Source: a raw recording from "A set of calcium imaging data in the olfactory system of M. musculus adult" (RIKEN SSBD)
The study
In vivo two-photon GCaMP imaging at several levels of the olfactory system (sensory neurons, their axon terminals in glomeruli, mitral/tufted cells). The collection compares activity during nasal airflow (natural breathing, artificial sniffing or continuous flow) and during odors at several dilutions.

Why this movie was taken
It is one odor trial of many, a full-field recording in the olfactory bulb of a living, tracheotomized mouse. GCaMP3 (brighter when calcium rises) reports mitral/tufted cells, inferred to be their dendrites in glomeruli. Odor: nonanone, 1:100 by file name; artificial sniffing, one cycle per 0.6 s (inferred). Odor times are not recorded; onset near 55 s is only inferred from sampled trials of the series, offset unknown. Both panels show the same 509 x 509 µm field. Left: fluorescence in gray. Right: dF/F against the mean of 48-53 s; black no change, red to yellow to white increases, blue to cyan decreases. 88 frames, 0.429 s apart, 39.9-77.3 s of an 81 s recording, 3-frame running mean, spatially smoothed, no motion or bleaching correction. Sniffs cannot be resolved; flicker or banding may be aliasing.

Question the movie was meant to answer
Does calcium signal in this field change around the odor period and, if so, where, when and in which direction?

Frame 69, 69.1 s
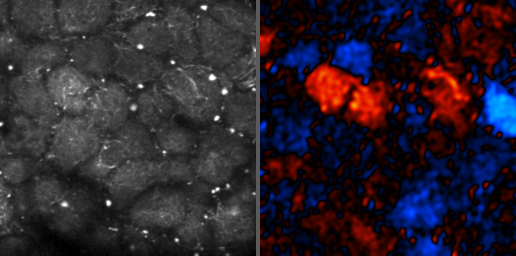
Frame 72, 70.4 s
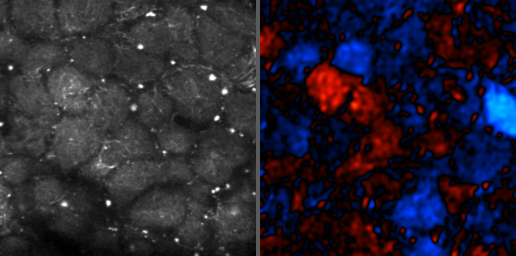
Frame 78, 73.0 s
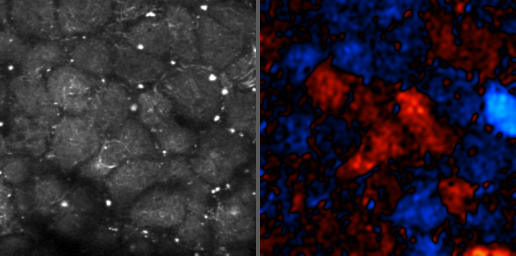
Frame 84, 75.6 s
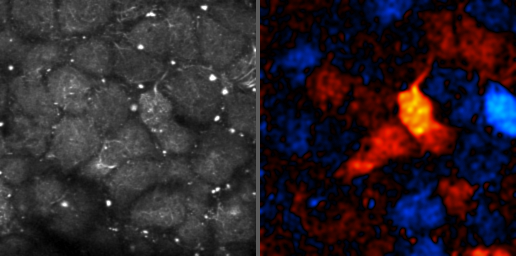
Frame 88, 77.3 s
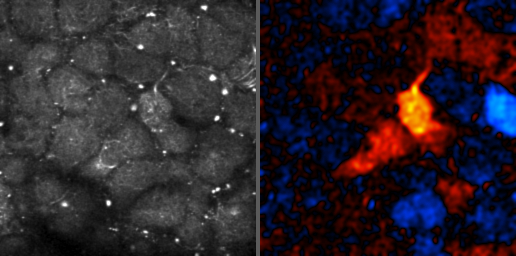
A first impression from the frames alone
A second excitation about 4-5 s after the odor collapse, climbing in sniff-like steps. Seen: the glomerulus responds strongly at 55.8 s, has mostly faded by 61 s and is silent at the collapse. A thread brightens at 71.3-71.7 s, the whole glomerulus at 73.0 s, with further steps at 74.7 and 76.0 s to about +76%. The notes report that both phases recur in two other nonanone trials. Knowledge: sniffs of 0.6 s sampled every 0.429 s alias to about 1.5 s, close to the step spacing. Inference: the late phase may be paced by airflow, so the odor may have changed how this glomerulus responds to plain air. The excitation is still high when the clip ends, so its duration is unknown.

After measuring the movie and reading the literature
A glomerulus fires again seconds after odor ends
In three of three repeats of one odor trial in one mouse, a single spot in the brain's smell center responded strongly, faded while its neighbors stayed active, went quiet when they stopped, then lit up again about 5 to 7 seconds later in small steps that follow a rhythm shared by the whole field, probably the artificial sniffs.

What cannot be tested comes first: there is no sniff trace, odor trace, sensory-terminal recording or odor-free control here. The event and its timing are measured; the cause is inferred.

A small glomerulus beside the field's brightest one gives two separate bouts of activity in 3 of 3 nonanone trials of one field. In the main movie it responds at once (above the +150% display limit), fades to +40% by 61 s while its neighbours stay bright, and sits slightly below baseline when responses across the field collapse near 68 s. It then climbs to +74% at 76.4 s and is declining when the clip ends. Its surround rises by about 10% and motion is below one pixel, so the second bout is local.

The inferred odor period was 12 s in each trial. The second rise passed 20 points 4.9, 5.4 and 6.8 s after its end. That variation, with other strongly driven glomeruli silent, argues against a valve-timed second pulse, though not against a weak leak.

The climb is stepped. A 0.6 s sniff sampled every 0.43 s should appear as a 1.52 s (0.66 Hz) ripple. The whole field carries it, before odor too, and the late rise peaks at 0.64-0.66 Hz in all three trials. Noise given the movie's own averaging rarely imitates this (0, 0 and 0.4% of simulations). The field's ripple shifts by 125-138 degrees between main and nonanone_1, and the late steps by 141; between main and nonanone_2 these are 8-10 and 7. In that second pair the steps align on the clock, not on odor offset. A shared clock therefore paces the steps, and it is probably the sniff. Only two phase comparisons exist, about three steps per trial, and other true frequencies would alias to the same line.

Pacing does not say what each sniff carries. The first reader's idea, that odor changed the response to plain air, is possible (15%), but residual nonanone would be paced identically. I favour high-affinity sensory neurons recovering from adaptation while trace odor remains (40%), over circuit rebound (30%). Against this, fast fade did not predict late rise across 28 parcels.

One detail was wrong: the upper process brightens after the glomerulus body, and the early strand lies within the glomerulus.

The source paper could not be read. The nearest paper opened, PMC8474650, reports ON-plus-OFF responses in 28 of 500 mitral/tufted glomerular measurements. What is left is a several-second quiet gap and a clock-locked climb in one glomerulus. Sensory-terminal imaging, a photoionization trace, a longer recording and a sniff-rate change after odor would separate the causes.

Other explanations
1. Bulb-circuit OFF or rebound excitation (about 30%). For: ON+OFF responses occur in M/T output and not in input in PMC8474650. Against: 5-7 s latency, long after neighbours went silent at about 69 s.
2. Odor-changed response to plain air, the first reader's reading (about 15%). For: steps follow the probable sniff clock; the edge glomerulus stays about 36% below baseline, so post-odor activity can change. Against: SL shows only 0.5-0.8 point of modulation before odor, and its phase there (45 and 158 deg shifts) does not follow the field cleanly. Residual odor would be paced the same way.
3. Second odor pulse or valve artefact (about 8%). Against: strongly driven neighbours stay at or below baseline; latency from offset varies by 2 s while the inferred odor period varies by about 0.1 s. A weak leak reaching only a high-affinity glomerulus is not excluded.
4. Spontaneous burst, centrifugal input or arousal (about 5%). Against: 3 of 3 trials, one glomerulus, nothing like it in about 15 s before odor.
5. Motion, focus or display artefact (about 2%). Against: shifts below 1 px, ring about 10% or less, seen in gray and colour.

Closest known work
Nearest: PMC8474650 (opened). Two-photon M/T glomerular output in mice; 28 of 500 measurements had both an on and an off response, 2 of 500 off only; complex dynamics not seen in sensory input. Same: single M/T glomeruli with ON and OFF beside ordinary ones. Differs: repeated odor pulses; no 5-7 s latency or stepped, clock-locked climb in the passages read (its supplementary traces were not viewable).
PMC3578271 (passages opened): OFF responses in juxtaglomerular cells and 2% of glomerular regions, latency tracking stimulus duration. No ON-gap-OFF sequence in passages read.
PMC3610170 (passages opened): M/T glomerular signals predicted by sniff timing; apparent offset responses can follow sniff bursts. Here constant artificial sniffing is inferred.
PMC6397952 (passages opened): M/T cells responsive to concentration decreases on a single-sniff scale; much faster.
PMC11908152 (passages opened): non-monotonic M/T glomeruli; cites peripheral adaptation at high concentration (Lecoq 2009, not open).
PMC4585128 (search abstract only): habituation after a 30 s odor; opposite direction.
PMC3761593 (not open): from memory the odor-afterimage paper; lead only.
Left as new: the quiet gap of several seconds and the stepped climb, in one glomerulus.

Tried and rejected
Motion/focus: shifts below 1 px. Neuropil: ring about 10% or less. Duplicate trials: the three movies differ in odor onset, late onset and clock phase. 'Process first': not borne out. Averaging: the 3-frame running mean cuts a 0.66 Hz ripple to about a fifth, so true step size is unknown; noise put through the same mean did not reproduce the ripple. Random-step simulations (six equal jumps, an arbitrary choice) also did not reach it (0 of 4000 per trial at the printed precision).

Against my reading: fast fade does not predict late rise; SL's weak pre-odor ripple does not follow the field phase closely; coherence between main and nonanone_1 at 0.85 Hz, a control frequency, was 0.67 in the odor epoch (0.97 at 0.66 Hz, other controls 0.16-0.33); nonanone_1's late ripple is weakest and its alignment cannot separate clock from offset. The second-largest rise, a small transient left glomerulus, goes from -11% to about +4%, mostly recovery. SL's sniff phase during odor versus after was not used: its odor-period ripple (1-1.5 points) may be contaminated by decay and its bright neighbour.

